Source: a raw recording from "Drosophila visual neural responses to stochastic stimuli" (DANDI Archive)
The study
The authors alter ion channel expression in single cell types of the fly motion-detection circuit and ask how the timing of excitatory and inhibitory inputs relates to the speed tuning of the direction-selective cells T4 (light edges) and T5 (dark edges). T4 receives excitation from Mi1 and Tm3 and inhibition from Mi4 and CT1.

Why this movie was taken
It is one of many recordings across genotypes, collected to compare T4/T5 responses to visual stimuli. This living female carries RNAi against the calcium channel cacophony in Mi4. Two-photon imaging (930 nm) of the optic lobe; T4 and T5 express GCaMP6f, brighter when calcium rises. Left: fluorescence, fixed contrast. Right: dF/F against each pixel's 25th percentile in the clip, black -65%, white +553%, so no change is dark grey; dim pixels are damped. The clip is the first 780 of 12762 raw frames, 4 averaged per frame (about 0.31 s), 0 to 59.69 s at the stated 13 Hz (a header says 3 Hz, taken as an error). Stimulus identity and times and the scale are not stored. Frames were already motion-corrected; 30 badly shifted raw frames were moved back, so black margins and jumps may appear. Horizontal stripes or uniform flicker are probably stray stimulus light. Smoothed by 1 px; bleaching uncorrected.

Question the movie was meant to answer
Does T4/T5 calcium change during the clip, and if so where, when and for how long?

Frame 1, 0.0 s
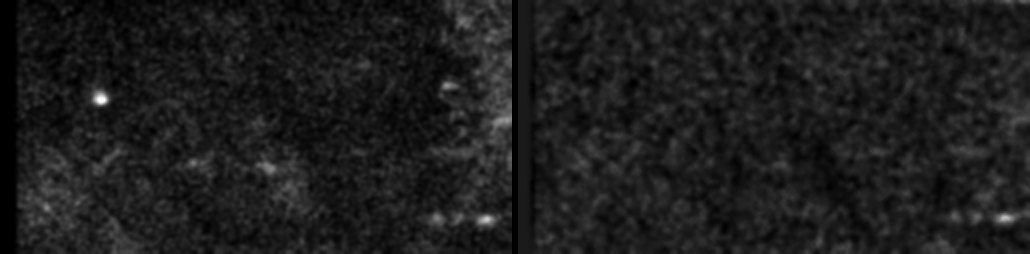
T4 and T5 are the fly's first direction-selective neurons. From other work, T4 dendrites sit in the proximal medulla and T5 dendrites in the lobula, and both send axons to the lobula plate, where four layers each carry one preferred direction. T4 compares inputs from neighbouring points in space: fast excitation from Mi1 and Tm3, offset from slower inhibition by Mi4 and CT1. Cacophony is the presynaptic calcium channel that triggers transmitter release, so its knockdown in Mi4 should weaken GABA release onto T4 and could change T4's speed tuning. T5 should be affected less directly, because Mi4 is not among its main inputs.

At this moment most of the labelled arbor is near its resting level. GCaMP6f is faint and patchy, with diffuse neuropil along two margins of the field and a mostly dark grey dF/F. The exception is a short row of small puncta within the neuropil at one margin, where dF/F is raised, suggesting that a few terminals or dendrites hold more calcium than their own baseline. An isolated bright spot elsewhere shows no matching dF/F, so it is probably steadily bright, perhaps a strongly expressing neurite or cell. One frame cannot tell whether the active puncta are stimulus-driven or spontaneous.

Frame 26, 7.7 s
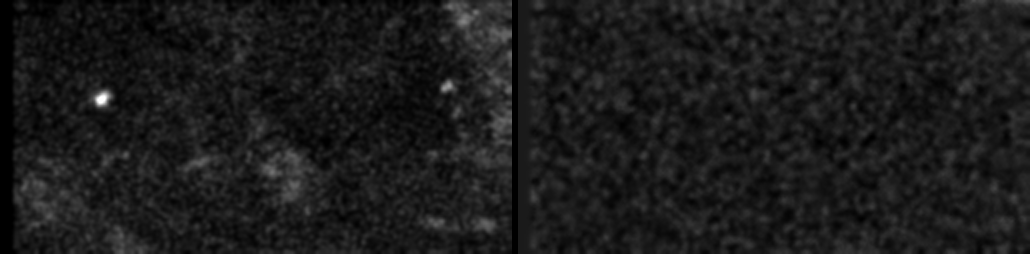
The active puncta at the neuropil margin slowly lose part of their raised signal over this interval, while the rest of the labelled T4/T5 arbor stays near baseline. The brightest punctum hardly changes for the first 1.2 s and then fades unevenly, losing about a third of its fluorescence by 7.7 s; its dF/F falls from about 80% to 20 to 40% and is still slightly raised. The sharp dip at 6.2 s comes when the tissue is displaced. GCaMP6f itself releases calcium at about 1 to 5 per second [PMC5138832], so a decline this slow would need input that tapers off, with calcium pumped out as entry wanes. However, the neighbouring marginal neuropil dims by about a sixth over the same time, so a slow focus drift or bleaching could cause part of it, and the onset was before the clip.

The isolated bright spot shows brief dF/F at 2.5 and 6.2 to 6.5 s, but only when it is displaced, so this is probably residual motion, not calcium. No response spreads across the neuropil, so nothing here yet reports a motion response or an effect of Mi4 cacophony knockdown.

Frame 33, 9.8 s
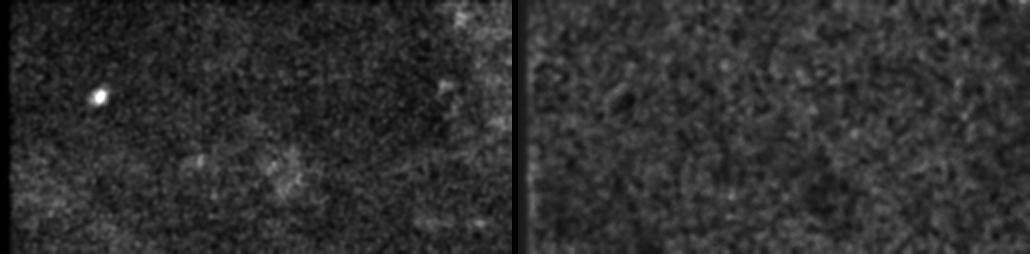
The T4 and T5 cells show no clear calcium response over these two seconds, although the whole field starts to brighten at about 8.6 s and climbs without a break to 9.8 s. The rise is also present in the dark gaps between labelled neuropil, where there is little GCaMP6f to report calcium. In dF/F, the brighter neuropil patches stand out as darker than their surroundings. Light added evenly would do this, because it is a smaller fraction of a bright baseline; a calcium response should instead favour the labelled arbors. Stray light from the stimulus screen is the likely source, and other flies in the study show the same rise at the same time, as a timed stimulus would give.

The light grows over more than a second, where a screen switched on at once would step within one frame. A bright edge beginning to uncover the screen would give such a ramp, but a slow uniform brightening would too. If it is an edge, it has probably not yet reached the part of the visual field that these processes serve. The brain jumps at 8.9 s without bringing any new patch of neuropil into view, and the spots beside the isolated bright structure at 8.6 s and 8.9 s are displacement.

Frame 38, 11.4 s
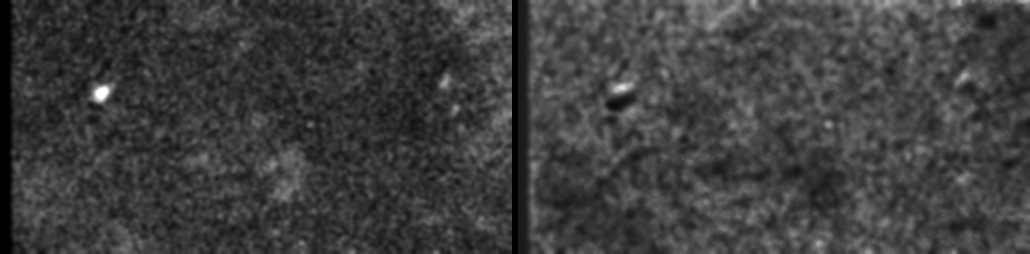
T4 and T5 stay almost silent as the added light keeps climbing through 11.4 s; the exception is a small knot of processes beside the larger neuropil cluster, which brightens weakly for about half a second from 10.2 s. The dark gaps brighten along with the labelled neuropil, and the brighter patches still look relatively dark in dF/F, so stray stimulus light explains the general rise better than calcium entry. The knot's rise stands above its own surroundings, so it is not simply added light, and it could be a few T4 terminals or dendrites answering the brightening. One small event this close to the noise needs a repeat.

The strongest local change, a bright and dark pair at the isolated bright structure at 11.4 s, is tissue displacement by a fraction of its width. One marginal punctum brightens slightly in the same frame while a neighbouring one dims, which fits the same shift.

In other work, Mi4 responds to light in a sustained way, whereas Mi1 and Tm3 are more transient [PMC7069908]. The light here is still changing, so this stretch does not test how T4 behaves in steady light with Mi4 release probably weakened.

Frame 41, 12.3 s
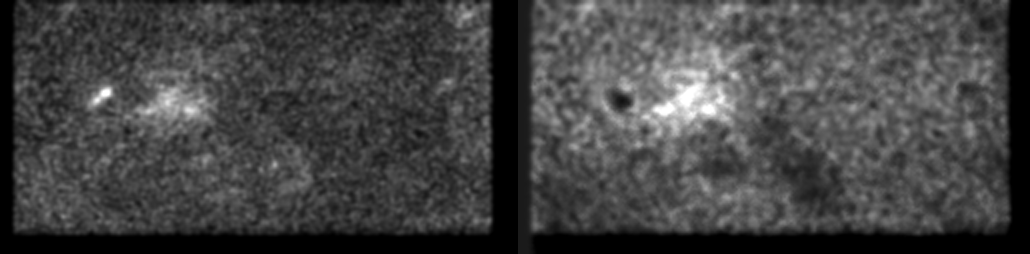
A local group of T4/T5 processes responds here with a strong calcium rise, which travels through the labelled tissue. GCaMP6f rises as a faint band at the field edge at 11.7 s, becomes two stronger lobes nearer the isolated bright structure at 12.0 s, and by 12.3 s forms a broader, brighter patch level with it. The front advances by two to three widths of that structure in 0.6 s while the structure itself moves by a quarter of its width or less, and stray light would not stay this local.

Movement of the tissue does not explain it. The frames were realigned, but the isolated structure and the marginal neuropil remain in view close to their usual places, and a larger jump at 8.9 s brought no such patch. A second recording with the same landmarks shows a patch advancing through the same processes at the same time, with less movement. The rise also falls in the last part of the light ramp. An edge crossing the fly's view should recruit neighbouring columns of the retinotopic map in sequence, with calcium entering as excitation outweighs inhibition, and that fits. Because the screen is brightening, the edge is probably light and the cells probably T4. Nothing here shows what the Mi4 knockdown changes.

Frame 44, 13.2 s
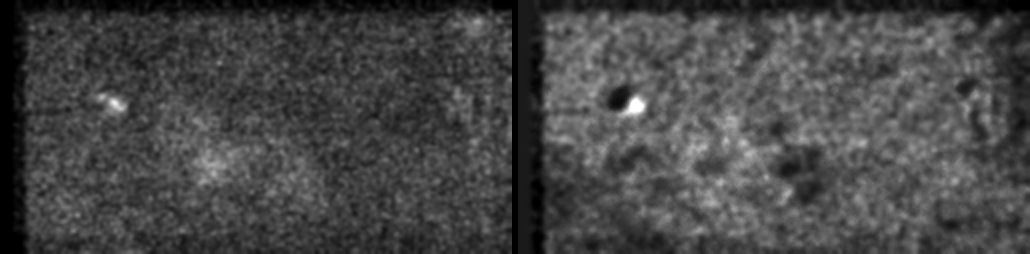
The calcium wave in the T4/T5 processes peaks beside the isolated bright structure at 12.6 s, moves on to the smaller usual cluster at 12.9 s, and has nearly faded by 13.2 s. The patch is compact with dim holes at 12.6 s, as a group of separate terminals or dendrites would be. Its signal then falls by about 60% in each 0.3 s, roughly 2.7 per second, which lies within the 1 to 5 per second at which GCaMP6f releases calcium [PMC5138832], so entry probably stops abruptly once the stimulus has passed. The smaller cluster brightens as the first patch fades and decays in turn.

This is the order expected when an edge crosses neighbouring columns. The landmarks stay close to their usual places at 12.6 and 12.9 s, and the same wave is present at the same time in a second recording of this field, so tissue slipping through focus is not needed to explain it. The stray light reaches its maximum at 12.9 s, as if the edge had by then almost filled the screen with light; T4 is therefore the likelier responder.

The bright and dark pair at the isolated structure at 13.2 s is displacement.

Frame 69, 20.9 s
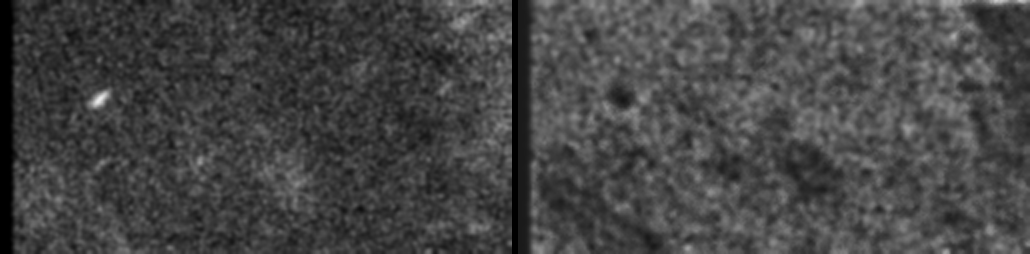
T4 and T5 fall quiet and stay quiet to 20.9 s, while the light that came on during their response holds almost level. The faint remnant of the 12.6 s wave is gone by about 15 to 16 s, and no patch follows. The brain jumps several times, most strongly at 15.4 s, without bringing any comparable patch into view, which argues further that the wave was calcium and not tissue slipping through focus. The marginal puncta remain visible at times as dim GCaMP6f spots without a sustained dF/F rise.

The dark gaps keep nearly constant raised light from about 14 s until just after 20 s, when the light begins to fall; the labelled neuropil and the isolated bright structure look relatively dark against it. So T4 and T5 responded while the light was rising but not while it stayed high. That is how cells driven by moving edges should behave: with a static bright screen, transient inputs such as Mi1 and Tm3 fall silent. Steady light does not drive T4 tonically here even with Mi4 release probably weakened, although CT1 inhibition is intact and the knockdown's strength is unknown.

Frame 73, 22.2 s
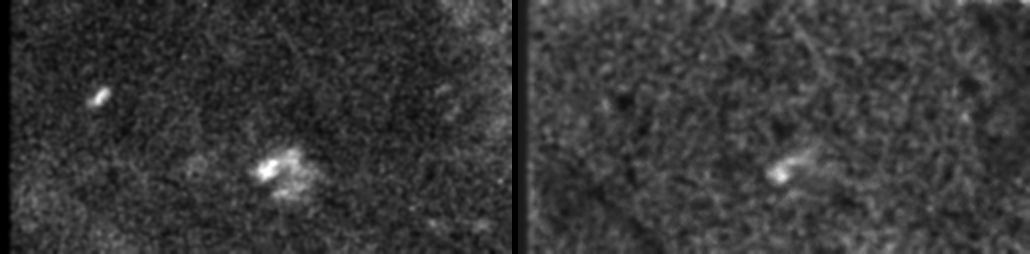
The larger usual cluster of T4/T5 processes takes up calcium over about a second, just as the stray light starts to go down. The GCaMP6f signal is faint at 21.2 s, shows separate lobes at 21.5 s and by 22.2 s stands more than twice its resting level above that rest. Stray light cannot cause the rise, because about a third of the added light is lost from the dark gaps over the same interval.

The dF/F rise is strongest along one edge of the cluster and an arm running from it, so some processes exceed their own baseline far more than others. A focus change is unlikely: the isolated bright structure and the marginal neuropil hold close to their places, and in a second recording of this field the same cluster brightens at the same moment. A thin neurite is also faintly raised at 22.2 s and may belong to the responding cells.

The coincidence with falling light suggests that a dark edge has begun to sweep the screen and reached the columns served by this cluster. T5, which signals dark edges, is then the likelier responder, although the movie does not separate T5 from T4.

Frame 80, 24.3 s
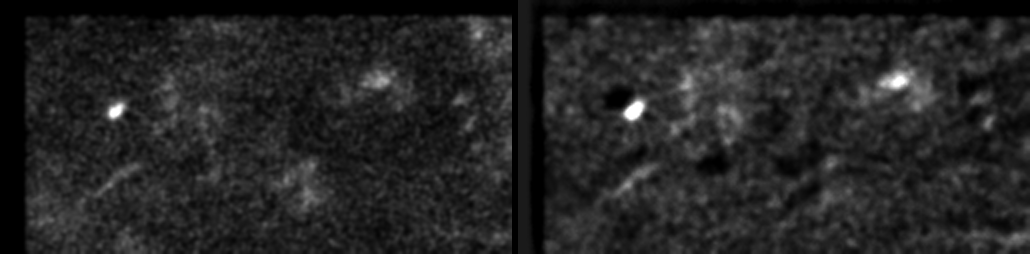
The larger T4/T5 cluster clears its calcium, and other processes respond as the light continues to fall. The cluster's GCaMP6f rise drops to about a third of its peak by 22.8 s and a tenth by 23.4 s, about 2 per second, in line with calcium entry ending and GCaMP6f releasing its calcium [PMC5138832]. The whole transient lasted about 1.5 to 2 s, with the cluster in place and the isolated bright structure hardly moving. A thin neurite in a far corner brightens from 22.5 to 23.1 s.

Lobed processes at the field edge then rise at 23.7 and 24.0 s. At 24.3 s a separate patch toward the puncta and diffuse neuropil beside the isolated structure brighten together. The brain jumps in that frame, and the isolated structure's bright and dark dF/F pair is that displacement. But the marginal neuropil keeps its usual pattern, simply shifted, so the focal plane has changed little and the new patches are probably calcium. A second recording of this field shows processes at the same places rising between 23.7 and 24.9 s. A dark edge crossing successive columns would produce this, probably through T5.

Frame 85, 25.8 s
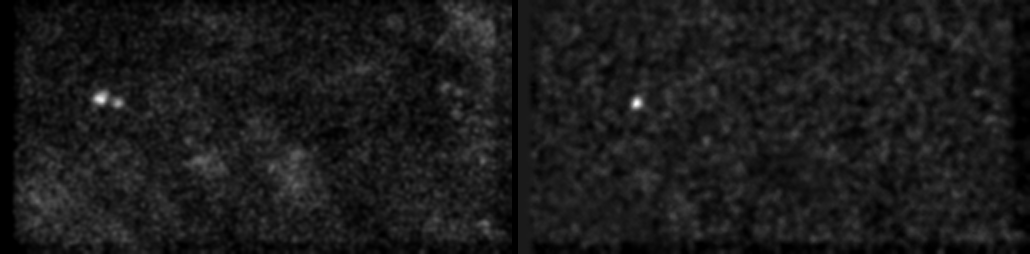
The dark-phase response of the T4/T5 processes runs its course and ends within this interval. The bright patch from 24.3 s has almost gone by 24.6 s, when lobed neuropil beside the isolated bright structure is raised. That breaks up by 24.9 s as the smaller usual cluster brightens, peaking at 25.2 s and dropping sharply by 25.5 s. The order, from the field edge at 23.7 s, past the isolated structure, to the smaller cluster, is the one followed by the wave from 11.7 to 12.9 s. The same columns thus seem to have been crossed in the same direction, first by an advancing light edge and now by a dark one. In other work, T4 and T5 with the same preferred direction share a layer of the lobula plate [PMC5582866], so T4 could have carried the first wave and T5 this one.

The isolated structure appears double at 24.9 and 25.8 s, with dF/F mainly at one of the two spots. It probably jumped within the averaged frames, since it is single between them.

The stray light returns to its dark level by about 25.8 s, and activity stops with it. As after the light wave, T4 and T5 stay silent once the screen is no longer changing.

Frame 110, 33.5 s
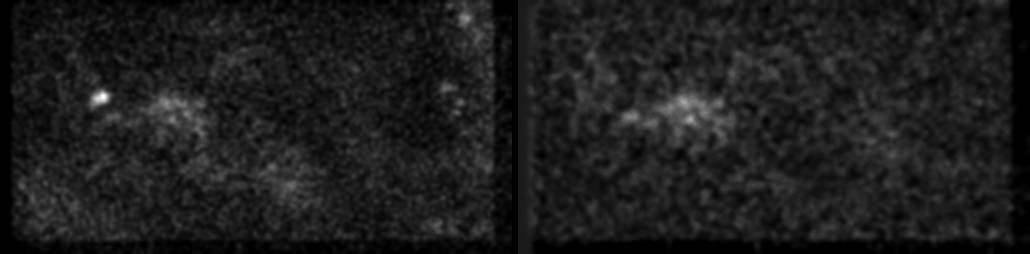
T4 and T5 stay at rest for about seven seconds in the dark, until a diffuse patch of processes beside the isolated bright structure takes up calcium at 33.2 to 33.5 s. From 26 to 32.3 s the usual neuropil clusters show no raised dF/F. The brain jumps strongly at 28.9 and 32.9 s, giving bright and dark pairs at the isolated structure, yet no patch appears in either frame; displacement alone does not bring these patches into view.

The new patch has raised dF/F across its width and in small spots reaching toward the isolated structure. By 33.5 s, after realignment, the landmarks are again near their usual places, so different tissue in focus is not the simplest reading. The dark gaps have meanwhile begun to brighten, from about 32.6 s, and the patch appears within a second of that. Stray light and local response have again started together, as at 11.7 s, and other flies show the same light rise at this time. A light edge entering the fly's view and exciting T4 fits best. Mi4 knockdown clearly leaves these cells able to respond, but its effect on their tuning cannot be read from this.

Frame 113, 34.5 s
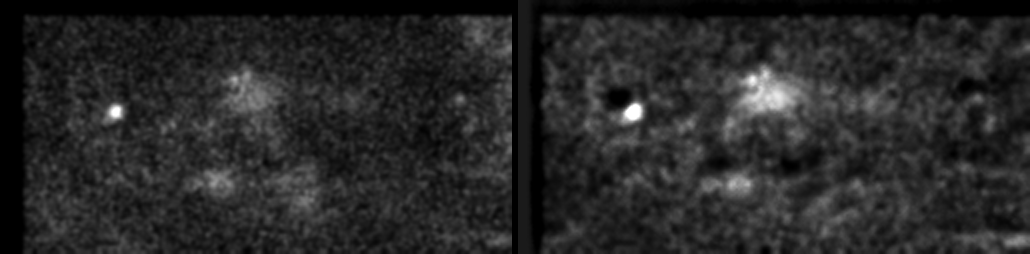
Calcium rises in one group of T4/T5 processes after another within a second, as the stray light continues to climb. The patch from 33.5 s opens into a broken ring by 33.8 s and is almost gone by 34.2 s, when the smaller usual cluster and a compact knot beside the larger one are at their brightest together. By 34.5 s both are fading, and a larger patch with small bright knots and dim gaps has appeared toward the field edge, with strong dF/F.

The smaller cluster now leads and processes nearer the field edge follow, the reverse of the order in the waves near 12 and 24 s. An edge moving the opposite way across the fly's view would do this, and since the screen is brightening it is probably a light edge driving T4. Other flies also respond in this window, and in a second recording of this field the activity moves toward the field edge at the same time.

The image is displaced from 33.8 to 34.5 s, which gives the isolated structure its bright and dark dF/F pair. The marginal landmarks move together and keep their pattern, so this is mainly a sideways offset and not a change of focal plane.

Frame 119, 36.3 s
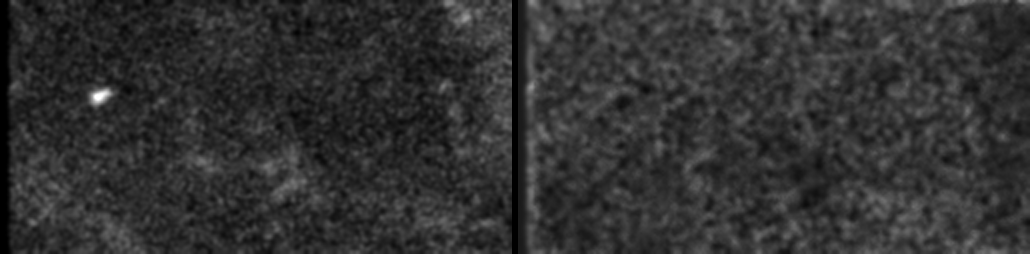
The calcium wave in the T4/T5 processes travels on for about another second, passes out of the field, and leaves the arbor at rest by 36.0 s. It is compact and bright at 34.8 s, has two lobes near the field edge at 35.1 s, narrows to a band at 35.4 s and leaves a faint trace at 35.7 s. The tissue it crosses lies back near its usual place from 35.1 s, so the advance is movement of activity through the processes, not drift of the brain.

An edge recruiting neighbouring columns produces such a continuous path. Behind the front, the signal falls by about two thirds in 0.3 s, near 3.6 per second, which is quick but within the 1 to 5 per second at which GCaMP6f releases calcium [PMC5138832]. The wave runs toward the field edge, whereas the waves near 12 and 24 s ran from it, so the edge is probably moving in the opposite direction. The stronger activity also runs along a neighbouring strip of processes, as might be expected if T4 cells with the opposite preference end in an adjacent layer [PMC5582866].

The stray light pauses at about half its full level from 35.1 to 36.3 s, so the sweep may be unfinished. The Mi4 knockdown's effect on tuning remains untested.

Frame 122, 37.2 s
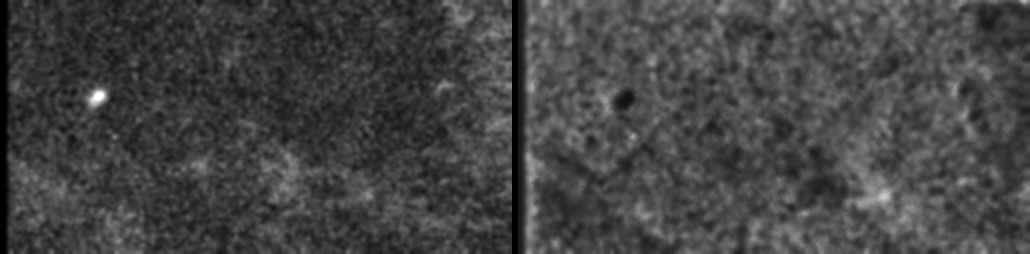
A small group of T4/T5 processes beyond the larger usual cluster starts a calcium rise as the stray light resumes its climb. Its dF/F lifts faintly at 36.6 s and forms two spots at 36.9 s. By 37.2 s one main spot remains, with a faint haze reaching toward the middle of the field. The signal in these processes increases in every frame and is well above its resting scatter by 37.2 s. The brain moves little, and although the isolated bright structure shifts slightly and falls below its baseline at 37.2 s, that is a displacement of about a quarter of its width.

The dark gaps gain dF/F from 36.3 to 37.2 s while the usual clusters stay relatively dark, so the light that paused at half strength is rising again. It could add to the haze, but not to such compact spots. Local calcium has now risen with this light in two places in turn, first in the strip that led to the field edge and now on the far side of the larger cluster. A light edge moving on to another part of the visual field and driving T4 there is the likeliest cause.

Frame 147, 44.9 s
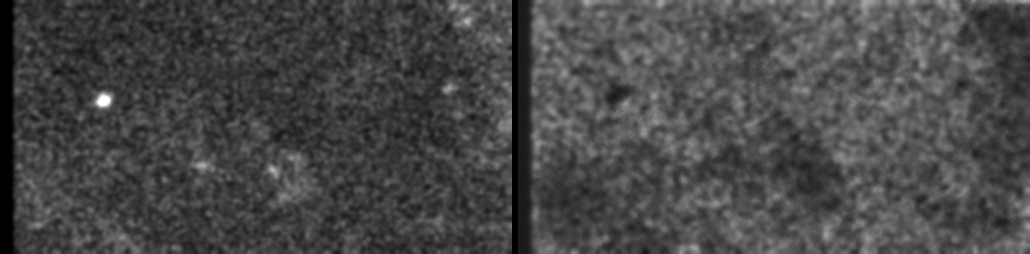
The T4/T5 processes beyond the larger usual cluster complete their calcium transient, then the arbor falls quiet. They form two linked lobes with strong dF/F, peak at about 38.2 s and have mostly decayed by 39.4 to 39.7 s. The signal stays above half of its peak for about two seconds, longer than in the waves near 12 and 35 s, so excitation probably lingered here or reached different cells in turn. The isolated bright structure stays within a few tenths of its width throughout. A second recording of this field also brightens in this neighbourhood from 36.9 to 39.7 s, though mainly in the larger cluster, so this is probably a response to the stimulus and not tissue passing through focus.

The stray light finishes its climb at about 38 s and then holds level to 44.9 s. Over that plateau the usual clusters hold position without raised dF/F. T4 and T5 again respond while the light is rising and fall silent when it is steady, as they did after 13 s. The rise with increasing light points to T4, but without a stimulus record or matched control, the effect of Mi4 knockdown on its speed tuning cannot be judged.

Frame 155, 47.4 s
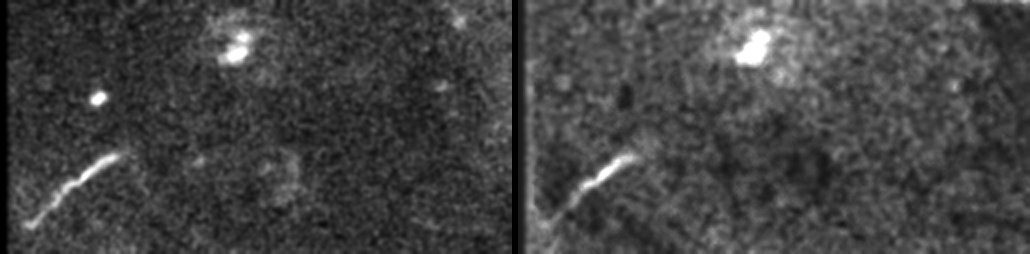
A strong calcium wave passes through the T4/T5 processes as the stray light begins to fall, after a quiet plateau to 45.8 s. At 46.2 s the smaller usual cluster and the knot beside the larger one brighten together, the same pair that fired together at 34.2 s. By 46.5 s the raised processes form a ring of small knots with dim gaps, by 46.8 s activity has moved toward the field edge, and at 47.4 s a very strong two-lobed patch lights up at the site that responded at 34.8 s. Responses at the same places, in the same order, during rising and then falling light suggest that T4 and T5 with the same preferred direction share these layers, driven by a light edge then and a dark edge now. That site was silent in the waves near 12 and 24 s, which ran the other way.

A long, straight neurite, dimly visible at rest, brightens in place about fivefold from 46.2 to 47.4 s, first mainly in one half. The landmarks move little and the same neurite brightens in a second recording of this field at this time, so it is probably a T4/T5 axon filling with calcium. The larger cluster stays quiet, so the response is confined to particular columns or layers.

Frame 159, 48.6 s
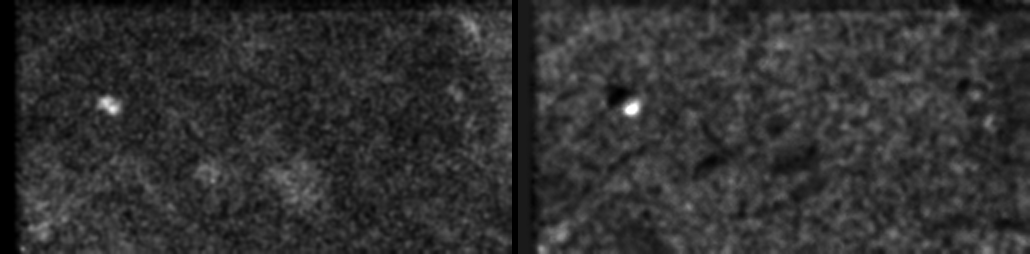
The T4/T5 processes clear their calcium in two steps. The very strong two-lobed patch at 47.4 s is reduced to two weak spots by 47.7 s and has little dF/F by 48.0 s. Its signal falls by about 60% in each 0.3 s, close to 3 per second, as did the wave at 12.6 s and within the 1 to 5 per second at which GCaMP6f releases calcium [PMC5138832]. Nothing faster than calcium clearance is needed, and the isolated bright structure and the marginal landmarks stay near their places to 48.3 s.

The neurite fades more slowly, to about 40% of its peak rise by 48.3 s. Calcium may be cleared more slowly from an axon, or entry may continue after the terminals have stopped. It is no longer distinct at 48.6 s, when the brain jumps, so its last decline cannot be followed exactly. The usual clusters stay without raised dF/F.

The isolated structure looks double at 48.6 s with a bright and dark dF/F pair, fitting a jump within averaged frames. The stray light is still falling, so the dark edge is probably still crossing the screen but has left the part of view that drove these processes.

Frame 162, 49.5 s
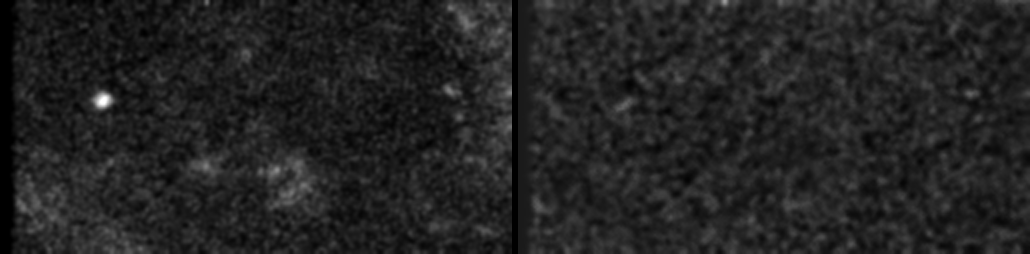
T4 and T5 settle to rest, with no calcium response anywhere in the labelled arbor by 49.2 to 49.5 s. The usual clusters and the marginal puncta are distinct in GCaMP6f, yet their dF/F does not rise above the surroundings, so these processes sit at their usual calcium level. The isolated structure is still doubled at 48.9 s with its bright and dark dF/F pair, but becomes a single spot with almost no dF/F by 49.2 s. Losing both signs of change together confirms a jump, not calcium clearance. The jump itself, about half the width of that structure, lit up no neuropil patch.

The dark gaps are now losing the last of their added light, and the clusters no longer look relatively dark. This is the tail of a fall that began at about 46 s, and the arbor's response came in its first half. That fits a dark edge that has already passed the columns imaged here and is finishing its sweep elsewhere on the screen, so the silence now does not mean that T5 failed to respond to darkening.

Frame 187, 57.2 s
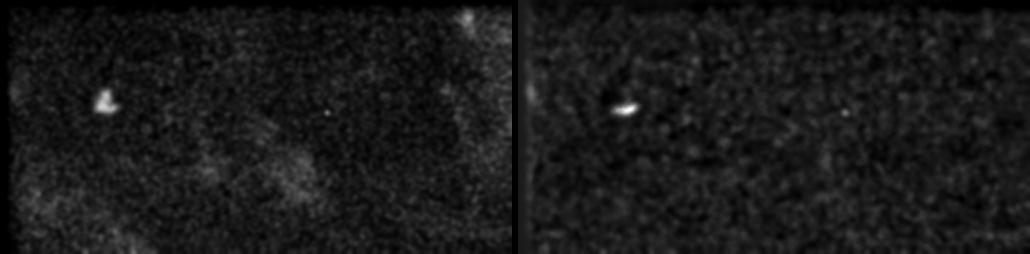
T4 and T5 remain at rest for nearly eight seconds, with no calcium rise in the usual clusters or the marginal puncta. From 50.8 to 56.0 s the knots within the larger cluster vary in GCaMP6f brightness but have no clear dF/F, so these variations stay within the usual range. The stray light finishes falling at about 50 s and then stays at its lowest level, so the screen is probably dark and still. As in the dark spell from 26 to 32 s, the cells are silent when the light is not changing, which is what edge-driven cells should do. The brain jumps by about half the width of the isolated structure at 51.7 s and no patch appears, further evidence that the earlier waves were calcium and not tissue carried through focus.

The isolated bright structure gains strong dF/F along one side at 56.0 s and is bent into two joined lobes at 57.2 s. The brain has shifted by then, and the marginal puncta and clusters look blurred, so displacement within the averaged frames is likelier than calcium entry. With no visible stimulus, this stretch gives the resting level of the Mi4-knockdown fly but no test of its tuning.

